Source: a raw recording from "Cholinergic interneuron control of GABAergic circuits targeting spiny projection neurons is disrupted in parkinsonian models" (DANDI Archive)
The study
Cholinergic interneurons release acetylcholine in the striatum, where it acts on GABAergic interneurons that regulate spiny projection neurons. The authors compare this circuit in healthy mice and mouse models of Parkinson's disease.

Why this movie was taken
It is one of many repeated trials, in control and model mice, measuring electrically evoked acetylcholine release. This is trial 1 in field 3, slice 1, of Parkinson's model mouse 1 (male C57BL/6; keywords list dopamine depletion). The 280 µm sagittal slice carries GRAB-ACh3.0, a membrane sensor that brightens when it binds extracellular acetylcholine, imaged by two-photon at 920 nm. Left: fluorescence, fixed contrast. Right: dF/F against the 3 s before the pulse, -20% (black) to +150% (white). The field is a disc 50 µm across (0.13 µm raw pixels, enlarged 3x); corners and central dot are unscanned. The 240 frames are about 51 ms apart, 0 to 12.28 s, cut from a 304-frame recording. One electrical pulse is logged at 4.95 s, from a bipolar electrode outside the field. Three-frame smoothing blurs timing slightly; fine flicker is photon noise; motion and bleaching are uncorrected. Any drug treatment is not given in the caption.

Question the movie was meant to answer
Does extracellular acetylcholine signal change around a single electrical pulse in this field, and if so when, where and for how long?

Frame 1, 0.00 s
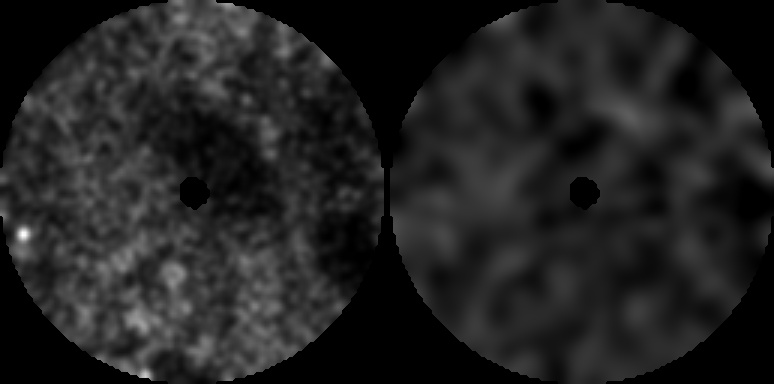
This patch of striatal neuropil is waiting near its resting acetylcholine level, about five seconds before the pulse. Cholinergic interneurons are only a few percent of striatal neurons, but their dense, branching axons supply most of the local acetylcholine. In slices they often fire spontaneously, and acetylcholinesterase normally clears each release quickly. Acetylcholine excites some GABAergic interneurons through nicotinic receptors, and these in turn inhibit spiny projection neurons; muscarinic autoreceptors on the cholinergic axons restrain further release. Dopamine also inhibits cholinergic interneurons through D2 receptors, so dopamine loss could alter this release.

The pulse should test how much transmitter these axons can release together, and how long it lasts. GRAB-ACh3.0 reports acetylcholine reaching the membranes that carry it, not firing or the inhibition downstream.

Sensor-bearing membranes form a fine, grainy mesh, as expected of packed thin processes. The dim areas near the centre and at one edge are probably cell bodies or fibre bundles with little sensor membrane; the compact bright spot may be a sensor aggregate or autofluorescence. In dF/F the neuropil lies close to zero, with only weak mottling that photon noise can explain. Because dF/F is relative, steady acetylcholine tone could be present yet invisible.

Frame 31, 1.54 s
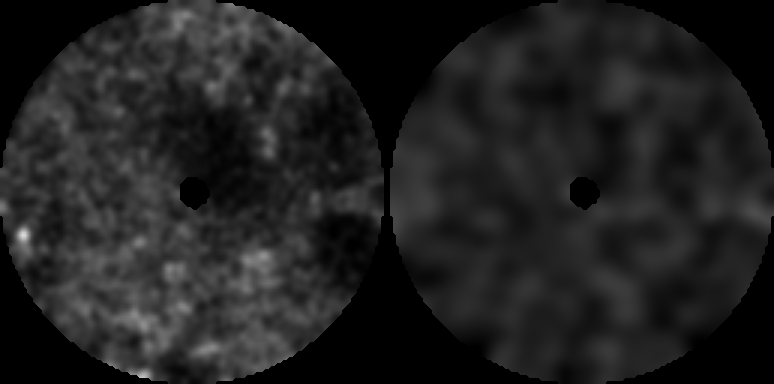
Extracellular acetylcholine stays near its resting level, with no release event that stands out from noise in these first 1.5 s. Faint dF/F patches appear in different places from one moment to the next, and none grows, spreads or decays as a pool of transmitter should. The field as a whole does sink slightly, from about 4% above the later reference level to about 2%. A similar early fall occurs in control and model fields alike, so it is probably the sensor bleaching as illumination starts rather than acetylcholine tone dropping.

This does not mean the cholinergic axons are silent. If their interneurons are firing, they are probably doing so out of step, with acetylcholinesterase clearing each small release before the sensor reports a clear rise; tonic or very local release could also hide in the noise. What is missing is a large, synchronous release.

The dim areas keep their places, which supports their being sensor-poor structures such as somata or fibre bundles. A small ring between two of them, near the edge, is probably sensor-bearing membrane around a process cut across.

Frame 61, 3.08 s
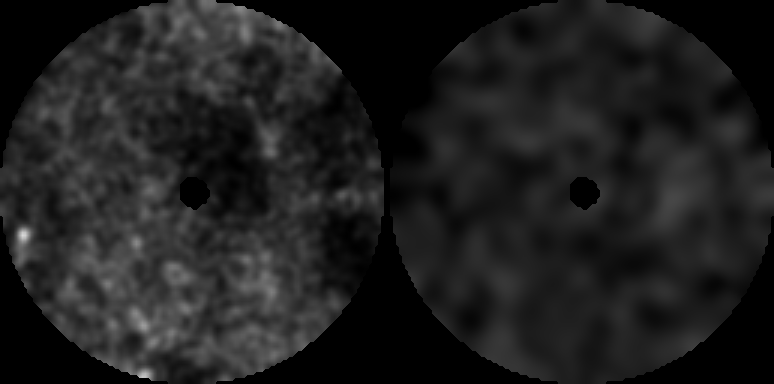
Extracellular acetylcholine still shows no change beyond noise, so the cholinergic axons have produced no detectable synchronized release by 3.08 s, nearly two seconds before the pulse. The faint dF/F patch between the central dim area and the field edge is the most visible now, but it has no matching precursor a quarter-second earlier, and similar patches come and go elsewhere. Such patches tend to appear around the sensor-poor areas, where few photons and a small baseline exaggerate noise, so they are weak evidence for local release.

From about 1.95 s the frames fall inside the reference window, so an average near zero is now partly built in; the informative point is that no brief surge rises above it. Release by single axons could still be too small or too quickly hydrolysed to see. The sensor-bearing mesh and dim areas hold their positions, so the tissue is stable enough to compare with the response after the pulse.

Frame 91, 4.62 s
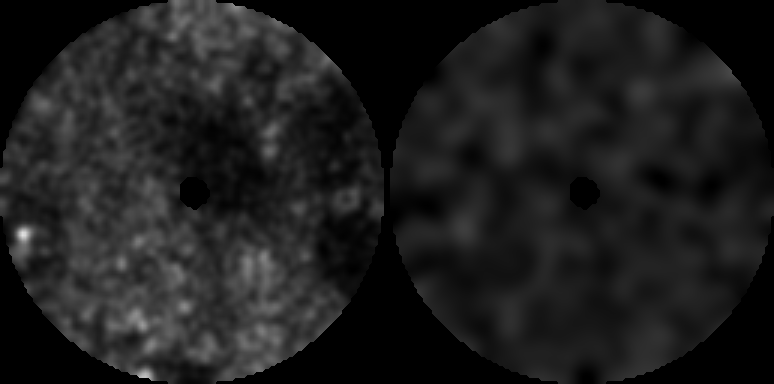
The cholinergic axons still produce no detectable synchronized release, and the neuropil stays near its resting acetylcholine level about a third of a second before the pulse. The dF/F patch seen at 3.08 s was gone a quarter-second later and later patches arise elsewhere, which supports reading it as noise, although a brief, very local release cannot be ruled out.

With no large acetylcholine surge in the preceding 4.6 s, the coming pulse should not be riding on the tail of an earlier one. The terminals are therefore probably free of the extra vesicle depletion and muscarinic autoinhibition such a surge would leave, though steady tone could still restrain them unseen. The small ring between the sensor-poor areas keeps its place and shape, so it is a real membrane-bounded structure, and the tissue remains stable. A field-wide rise after 4.95 s would stand out clearly from this baseline.

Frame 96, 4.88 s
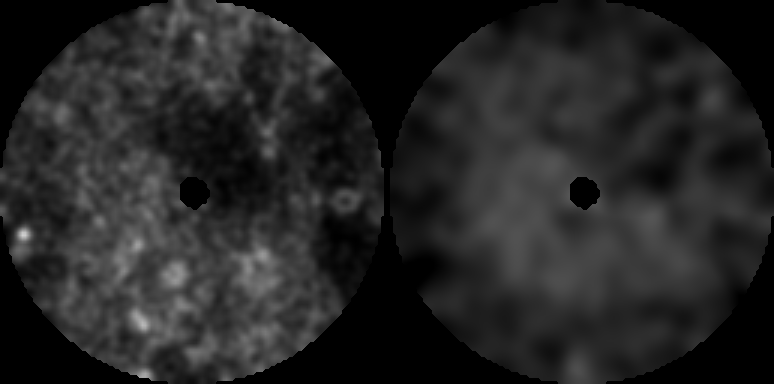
Cholinergic axons are probably beginning a synchronized release, so extracellular acetylcholine is rising across the middle of this neuropil. The sensor stays at baseline through 4.83 s, then dF/F climbs at 4.88 s to roughly 20-25% on average within about 11 µm of the centre, while the outermost rim has not changed. Unlike the earlier noise patches, this rise is broad and continuous, strongest around the centre and in the sensor-rich neuropil below and to one side.

The apparent lead over the 4.95 s pulse is most likely temporal smoothing, which mixes in the next frame, and is not good evidence of spontaneous release. The pulse probably fires many axons at once, opening calcium channels and driving vesicle fusion at scattered varicosities whose acetylcholine pools overlap.

The centre-before-rim order probably says nothing about acetylcholine spreading outward: other fields, in control and model mice, show it at the same frame, as expected if the rim is scanned before the pulse and the centre after it. The sensor-poor areas seem to change less, but dF/F is damped where the tissue is dim, so this is weak evidence.

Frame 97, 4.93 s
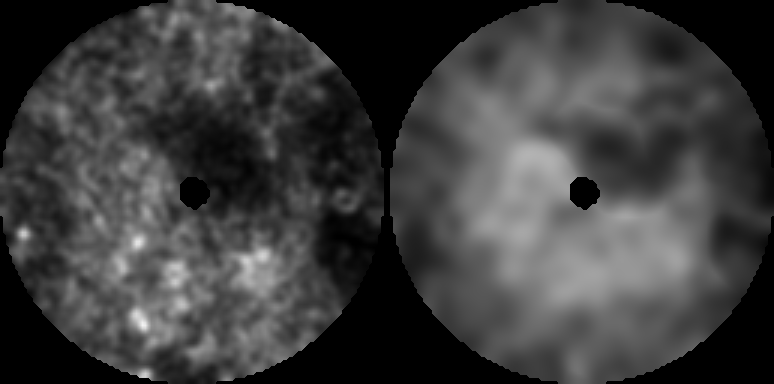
Cholinergic axons have now released acetylcholine across most of this neuropil, and the sensor is still rising steeply. In one frame dF/F goes from about 25-30% to very roughly 75-90% in the strongest neuropil, which wraps around the central sensor-poor area. This fits many varicosities firing together and briefly outpacing acetylcholinesterase. With temporal smoothing and the sensor's own binding time, the steepness of the climb does not give the speed of release.

The rim has also started to rise, to about 20%, but lags. The same lag appears in control fields stimulated at the same point in the scan, so scan order explains it and outward spread of acetylcholine remains unproven.

The central sensor-poor area looks close to baseline in dF/F mostly because the map damps dim places. Its fluorescence has already risen by about 40%, roughly half as much as the neuropil around it. That little signal probably comes from sensor membrane just above, below and around a soma or bundle, diluted by background that does not sense acetylcholine.

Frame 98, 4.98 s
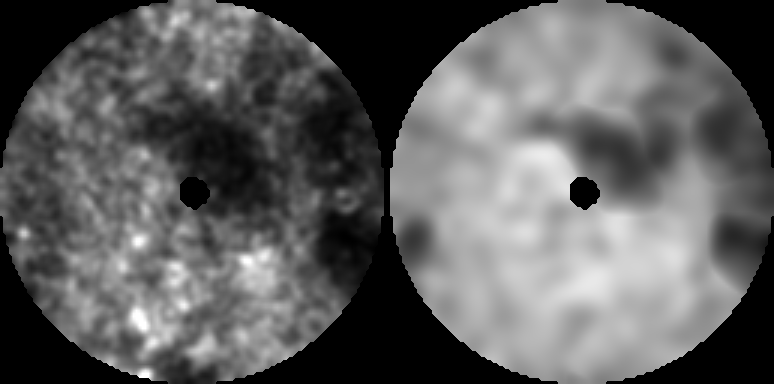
Acetylcholine is now raised throughout this neuropil, and the sensor is still climbing. Most membrane reads roughly 80-105% dF/F, and the strongest, beside and below the central sensor-poor area, reaches 115-130%.

The rim, at about 20% one frame ago, is now near 75% against just over 100% in the centre. Acetylcholine diffusing from the centre would probably need several times longer than 50 ms to cross 25 µm, so this favours near-simultaneous release from varicosities across the field, with scan order and smoothing explaining the lag. The remaining patchiness could reflect uneven release, sensor density or noise.

The central area and those at one edge stay lower, though less than dF/F suggests because dim places are damped there: their fluorescence is up by roughly 35-70%. This fits cell bodies or fibre bundles, which exclude extracellular acetylcholine but lie among responding membrane. The compact bright spot at the opposite edge also sits in a weakly responding patch, so it is probably autofluorescent material or sensor trapped inside a cell, whereas bright neuropil elsewhere responds strongly.

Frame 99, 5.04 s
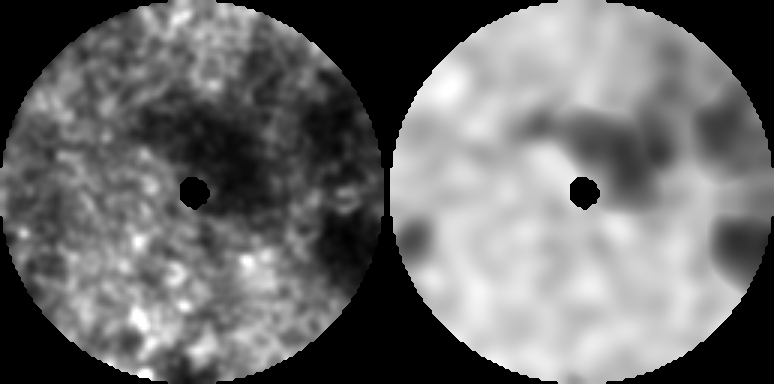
Extracellular acetylcholine is now reported as high across the whole neuropil about 90 ms after the pulse, but the climb is slowing. Most sensor-bearing membrane reads roughly 100-120% dF/F, the strongest about 130-140%, and a patch near the rim is close to the top of the scale. Neuropil beside the central sensor-poor area, which rose first, has barely changed, while the rim has drawn level with it. That supports release throughout the field, with scan order and smoothing explaining most of the earlier delay.

The release itself is probably already over: one pulse triggers mostly brief vesicle fusion, and the sensor takes tens of milliseconds to respond. A rising signal therefore does not prove that release still outpaces acetylcholinesterase, because free acetylcholine could already be falling.

The sensor-poor areas have risen less than the neuropil, roughly 50-80% in fluorescence, and look lower still in the damped dF/F. The core of the compact bright spot has hardly responded, while small differences within the neuropil shift between frames and are mostly noise.

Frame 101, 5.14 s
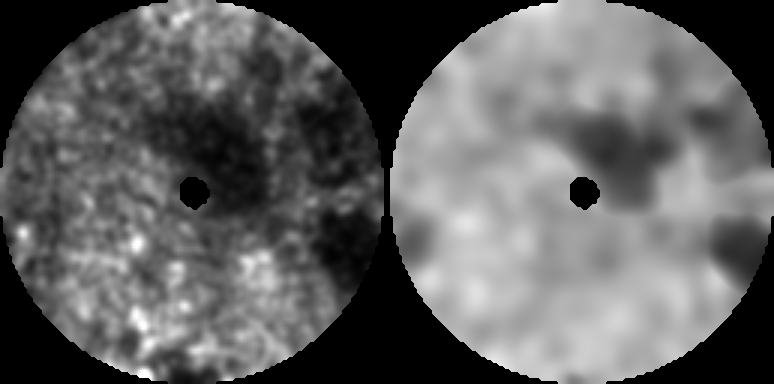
Acetylcholine clearance now outweighs any remaining release, so the sensor signal has turned over and is falling across the whole neuropil. From its highest level at 5.04 s, about 90 ms after the pulse, most sensor-bearing membrane drops through 5.09 s to very roughly 85-100% dF/F. The fall is shared across the field and far faster than bleaching, which fits a single synchronized release followed by hydrolysis by acetylcholinesterase, with some loss by diffusion.

Free acetylcholine has probably fallen further than this, because the sensor needs time to release its ligand. Unbinding is not the whole story, though: only about 15% of the peak has gone in 100 ms, while in two control fields of this study the same sensor loses about a quarter to nearly half. Acetylcholine therefore probably lingers longer here, unless the larger signal brings the sensor nearer saturation.

Neuropil just below the centre is now somewhat lower than much of the rim. The centre led the rise and now leads the fall, as it does in other fields, which points to scan delay rather than uneven clearance. The sensor-poor areas remain less raised than the neuropil.

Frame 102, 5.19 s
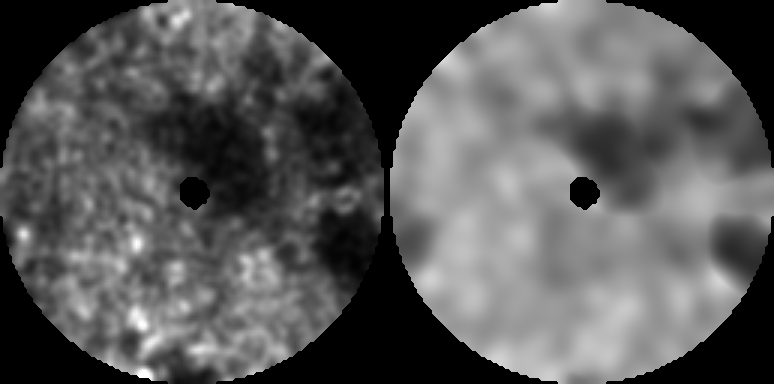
Extracellular acetylcholine is still being cleared, with no sign of a second release: most sensor-bearing membrane slips from very roughly 85-100% to 70-90% dF/F, so nearly three-quarters of the peak remains 240 ms after the pulse. Neuropil on all sides of the sensor-poor areas declines together, as expected if acetylcholinesterase is acting throughout the tissue rather than acetylcholine draining toward one side.

This is slower than the sensor itself requires, because in control fields of this study its signal is at or below half by the same interval after the peak. Slower hydrolysis, a larger release that loads the enzyme or sensor, or an unreported drug could each prolong it. Any nicotinic excitation of GABAergic interneurons probably began within milliseconds of release. Muscarinic autoreceptors, which are reported to be reduced after dopamine loss (PMC11578179), may now be restraining the cholinergic axons, but neither is visible here.

The sensor-poor area at the edge above the small ring darkens more than its surroundings, but so few photons come from it that this is weak evidence for faster local clearance. Neuropil just below the centre remains slightly lower than the nearby rim, as the scan delay would produce.

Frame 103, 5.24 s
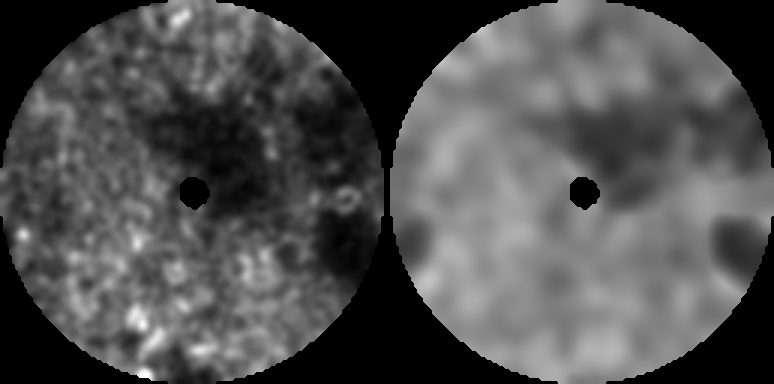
Clearance continues to bring extracellular acetylcholine down across the neuropil, with no sign of a second release. Most sensor-bearing membrane now reads very roughly 60-80% dF/F, about three-fifths of its peak some 290 ms after the pulse. The decline since 5.04 s has been gradual and shared, which fits one synchronized release followed by acetylcholinesterase hydrolysis, with unbinding from the sensor adding some delay. If the cholinergic axons had kept releasing strongly, the signal should have levelled off or risen again, although weak late release could hide in this tail.

Patches within the neuropil reshuffle between frames, so they do not mark fixed release or clearance sites. The dark spot in the sensor-poor area above the small ring has changed shape and softened, which further weakens the case for faster local clearance there. The lower part of the central sensor-poor area has darkened instead, but its few photons make that equally weak evidence.

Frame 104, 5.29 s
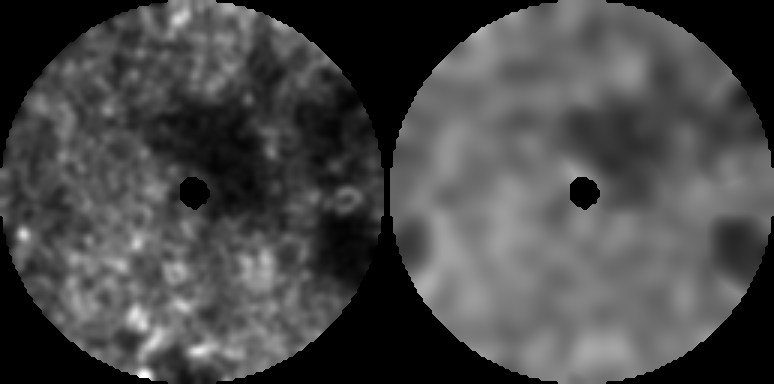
The neuropil continues to lose its acetylcholine signal, and the cholinergic axons show no second release. Most sensor-bearing membrane now reads very roughly 45-70% dF/F, about half its peak, 340 ms after the pulse. The signal has therefore taken about 250-280 ms to halve, much longer than its rise and longer than the roughly 130-160 ms seen in two control fields with the same sensor. Sensor unbinding alone cannot explain that difference, so acetylcholine has probably stayed raised for longer here. In striatal slices, inhibiting acetylcholinesterase lengthens this sensor's decay after one pulse without changing its peak (PMC13449880), so clearance can set the pace. A larger release or partial sensor saturation is an alternative.

The neuropil is losing its contrast with the sensor-poor areas. Those still look dark in the damped dF/F, but their fluorescence remains roughly 35-45% above rest, not far below the neuropil. The dark patch in the lower part of the central one has softened again, so it was probably noise.

In dopamine-intact striatum, the pulse would also release dopamine, which can inhibit cholinergic interneurons through D2 receptors. That brake is probably weakened here, but this single trial cannot show whether its loss changes the response.

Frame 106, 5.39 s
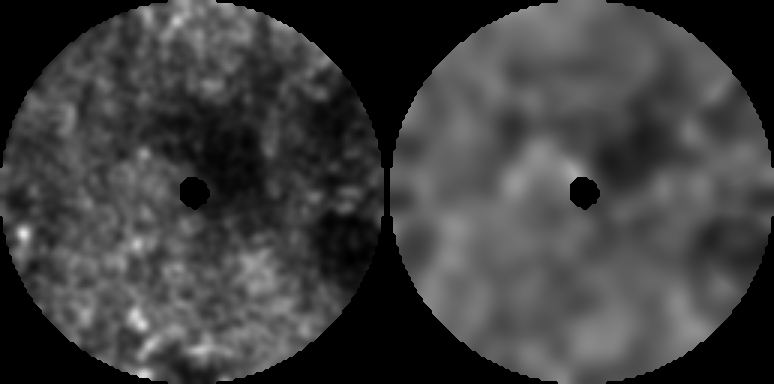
Acetylcholine clearance continues across the neuropil 440 ms after the pulse, with no field-wide second release. Most sensor-bearing membrane slips through 5.34 s to very roughly 35-55% dF/F, a little over a third of its peak. Each step is now smaller than those just after the peak, as expected of a roughly exponential decay from acetylcholinesterase hydrolysis and sensor unbinding. A steady new supply from the cholinergic axons would instead have held the signal up.

A small arch of neuropil bordering the central sensor-poor area stays higher, at roughly 60-75%, at both 5.34 and 5.39 s. It was also among the strongest responders on the rise, so a locally larger response, late release from a few varicosities or slower local clearance could do this. Smoothing makes neighbouring frames share photons, however, so two frames are weak evidence; it would need to outlast the surrounding decay.

The central sensor-poor area has almost the same fractional rise as the neuropil in its fluorescence, roughly 35-40%, and looks darker in dF/F mainly because dim places are damped. Both remain clearly above rest.

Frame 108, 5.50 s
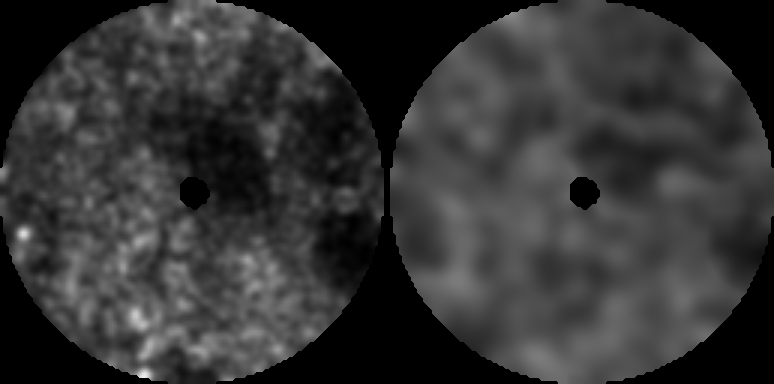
Acetylcholine clearance is well advanced across the neuropil 550 ms after the pulse, with most sensor-bearing membrane now at very roughly 20-40% dF/F, about a quarter of its peak. The signal first halved by about 5.29 s and has roughly halved again in the 200 ms since. Such a fairly constant half-time fits one dominant first-order process, probably acetylcholinesterase removing acetylcholine well below saturation, with the sensor's own unbinding adding delay. It gives no sign of a late component from the cholinergic axons, although weak asynchronous release could still hide here.

The arch beside the central sensor-poor area has fallen with its surroundings, to about 41%, but stays some 10-12 percentage points above them. Comparable patches of neuropil differ by nearly as much, so this could be a slightly stronger local response and is poor evidence for late release. A strip of neuropil near the compact bright spot stays higher by about 20 points or more, but smoothing and patchy noise make that weak evidence for slower clearance.

The neuropil has not yet returned to rest.

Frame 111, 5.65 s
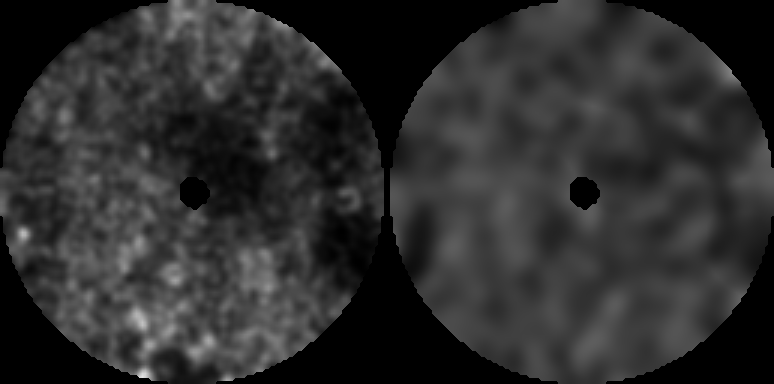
Acetylcholine clearance is nearing its end across the neuropil 700 ms after the pulse, with most sensor-bearing membrane down to very roughly 10-30% dF/F. The decline is small at each step, and the loss since 5.50 s corresponds to a half-time near 280 ms, slightly slower than the preceding 200 ms. The cholinergic axons show no rebound or second synchronized release. What remains is probably a mixture of acetylcholine still being hydrolysed and sensor still unbinding, which cannot be separated here; in control fields of this study the same sensor is already close to baseline this long after the pulse.

The arch beside the central sensor-poor area has now merged with its surroundings, and the strip near the compact bright spot has almost done so, so neither gives good evidence of slower clearance. The patch around that spot is now at or slightly below baseline, which supports its being a weak responder, though noise could explain the dip.

The central sensor-poor area has lost nearly all its contrast with the neuropil, as expected when the surrounding response fades. A weak field-wide elevation still remains.

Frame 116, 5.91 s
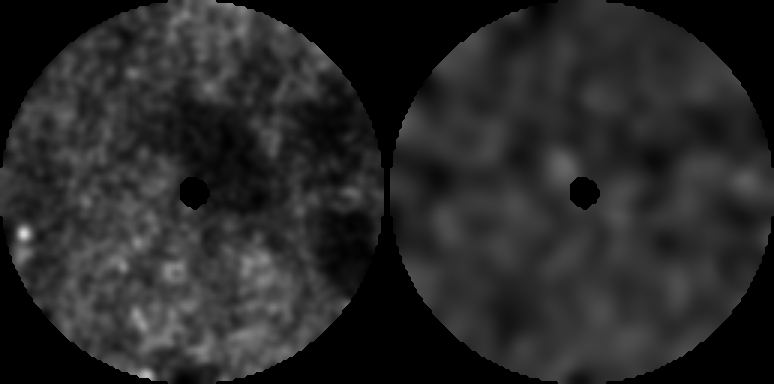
Acetylcholine clearance is nearly complete across the neuropil 960 ms after the pulse, with most sensor-bearing membrane at very roughly 0-20% dF/F. The decline since 5.65 s is shared but slower than before, with a half-time near 350 ms, so the last tenth or so of the response is leaving as a small slow tail. The cholinergic axons show no second field-wide release. The remaining elevation could be sensor still unbinding, acetylcholine escaping slowly from poorly cleared spaces, weak asynchronous release or slightly raised tone.

A small patch of neuropil beside the central sensor-poor area goes against this trend, emerging faintly at 5.81 s and standing at roughly 40-50% at 5.86 and 5.91 s. Spontaneous release from one or a few varicosities could produce it, but smoothing makes these frames share photons and noise is high next to the unscanned centre, so noise is at least as likely unless it lasts.

The small ring looks blurred, but no more than photon noise allows, and the tissue has not measurably shifted.

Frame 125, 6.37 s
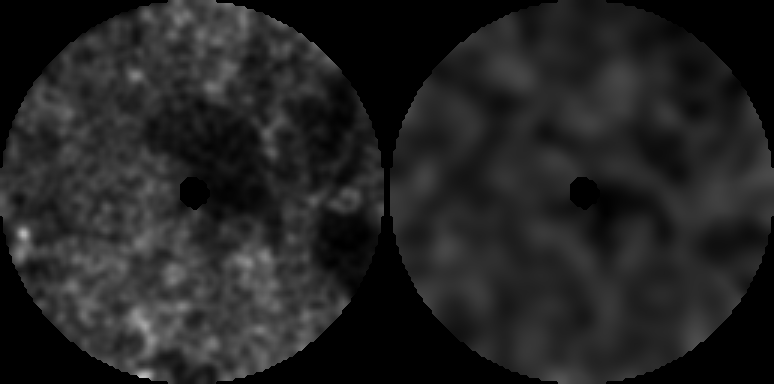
Acetylcholine is close to its resting level across this neuropil 1.4 s after the pulse, with most sensor-bearing membrane at very roughly 0-10% dF/F amid patchy noise. The average is still about 5% above the pre-pulse level, so clearance is nearly but not quite complete. The decline from 5.91 s was slow and shared, and the cholinergic axons showed no second field-wide release that stands out from noise, so this trial looks like one synchronized release followed by clearance with a small slow tail.

The patch beside the central sensor-poor area faded at 5.96 s and was gone by 6.06 s, so it gives no good evidence of spontaneous release. Another, between the central area and the small ring, stood out at about 30-35% at 6.22-6.27 s and had gone by 6.32-6.37 s. Local release could do this, but patches of this height also arise by chance before the pulse, so noise is at least as likely. The ring and the compact bright spot vary in sharpness without any measurable movement of the tissue.

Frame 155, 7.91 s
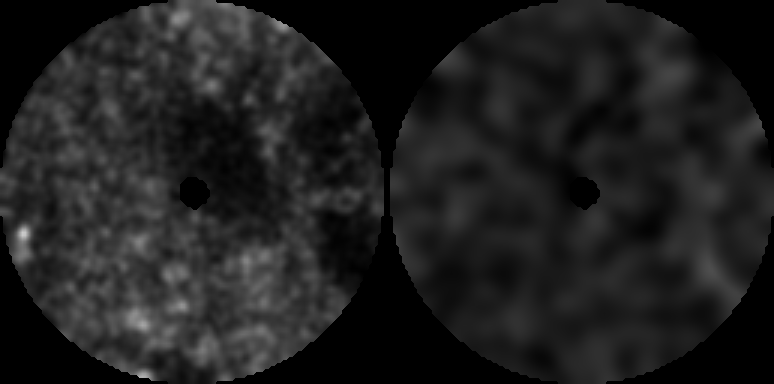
Extracellular acetylcholine has settled at its pre-pulse level across this neuropil nearly 3 s after the pulse, and the cholinergic axons show no second field-wide release. The small elevation left at 6.37 s fades over the next second or so, and by 7.40-7.91 s most sensor-bearing membrane averages about zero dF/F, perhaps a few percent below. The last of the evoked acetylcholine has therefore probably been hydrolysed and unbound from the sensor.

A true dip below rest could reflect reduced tone, because cholinergic interneurons can pause after excitation and muscarinic autoreceptors restrain their terminals. Here the difference is within the noise, and slight bleaching or focus drift could produce it too.

Weak patches appear beside the small ring and, at 7.91 s, below the sensor-poor area near the rim, but they change place between moments and cluster where photons are few, so they are poor evidence for local release. The sensor-poor areas and ring remain recognisable, so the tissue is still broadly in register.

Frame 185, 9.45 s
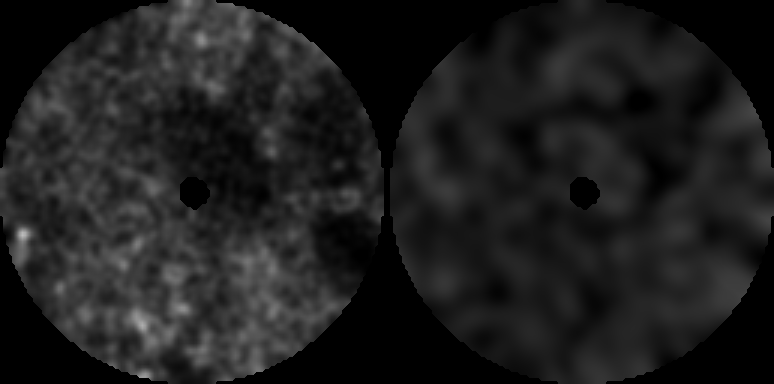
Extracellular acetylcholine stays at its resting level 4.5 s after the pulse, and the cholinergic axons produce no second field-wide release. Most sensor-bearing membrane averages about zero dF/F or a couple of percent below, very slightly lower than at 7.91 s. A pause in cholinergic interneuron firing would usually end within about a second, so a small offset that slowly deepens fits sensor bleaching better, continuing the gentle fall seen before the pulse, although lower tone remains possible.

Faint patches, including a curved one over the central sensor-poor area now, are absent or differently placed a quarter-second earlier, so they are probably noise. The small ring sharpens and softens without moving, which photon noise alone can produce. With no evoked signal left in the neuropil, the acetylcholine response appears transient, though the cholinergic terminals may still be replenishing vesicles, which this sensor cannot show.

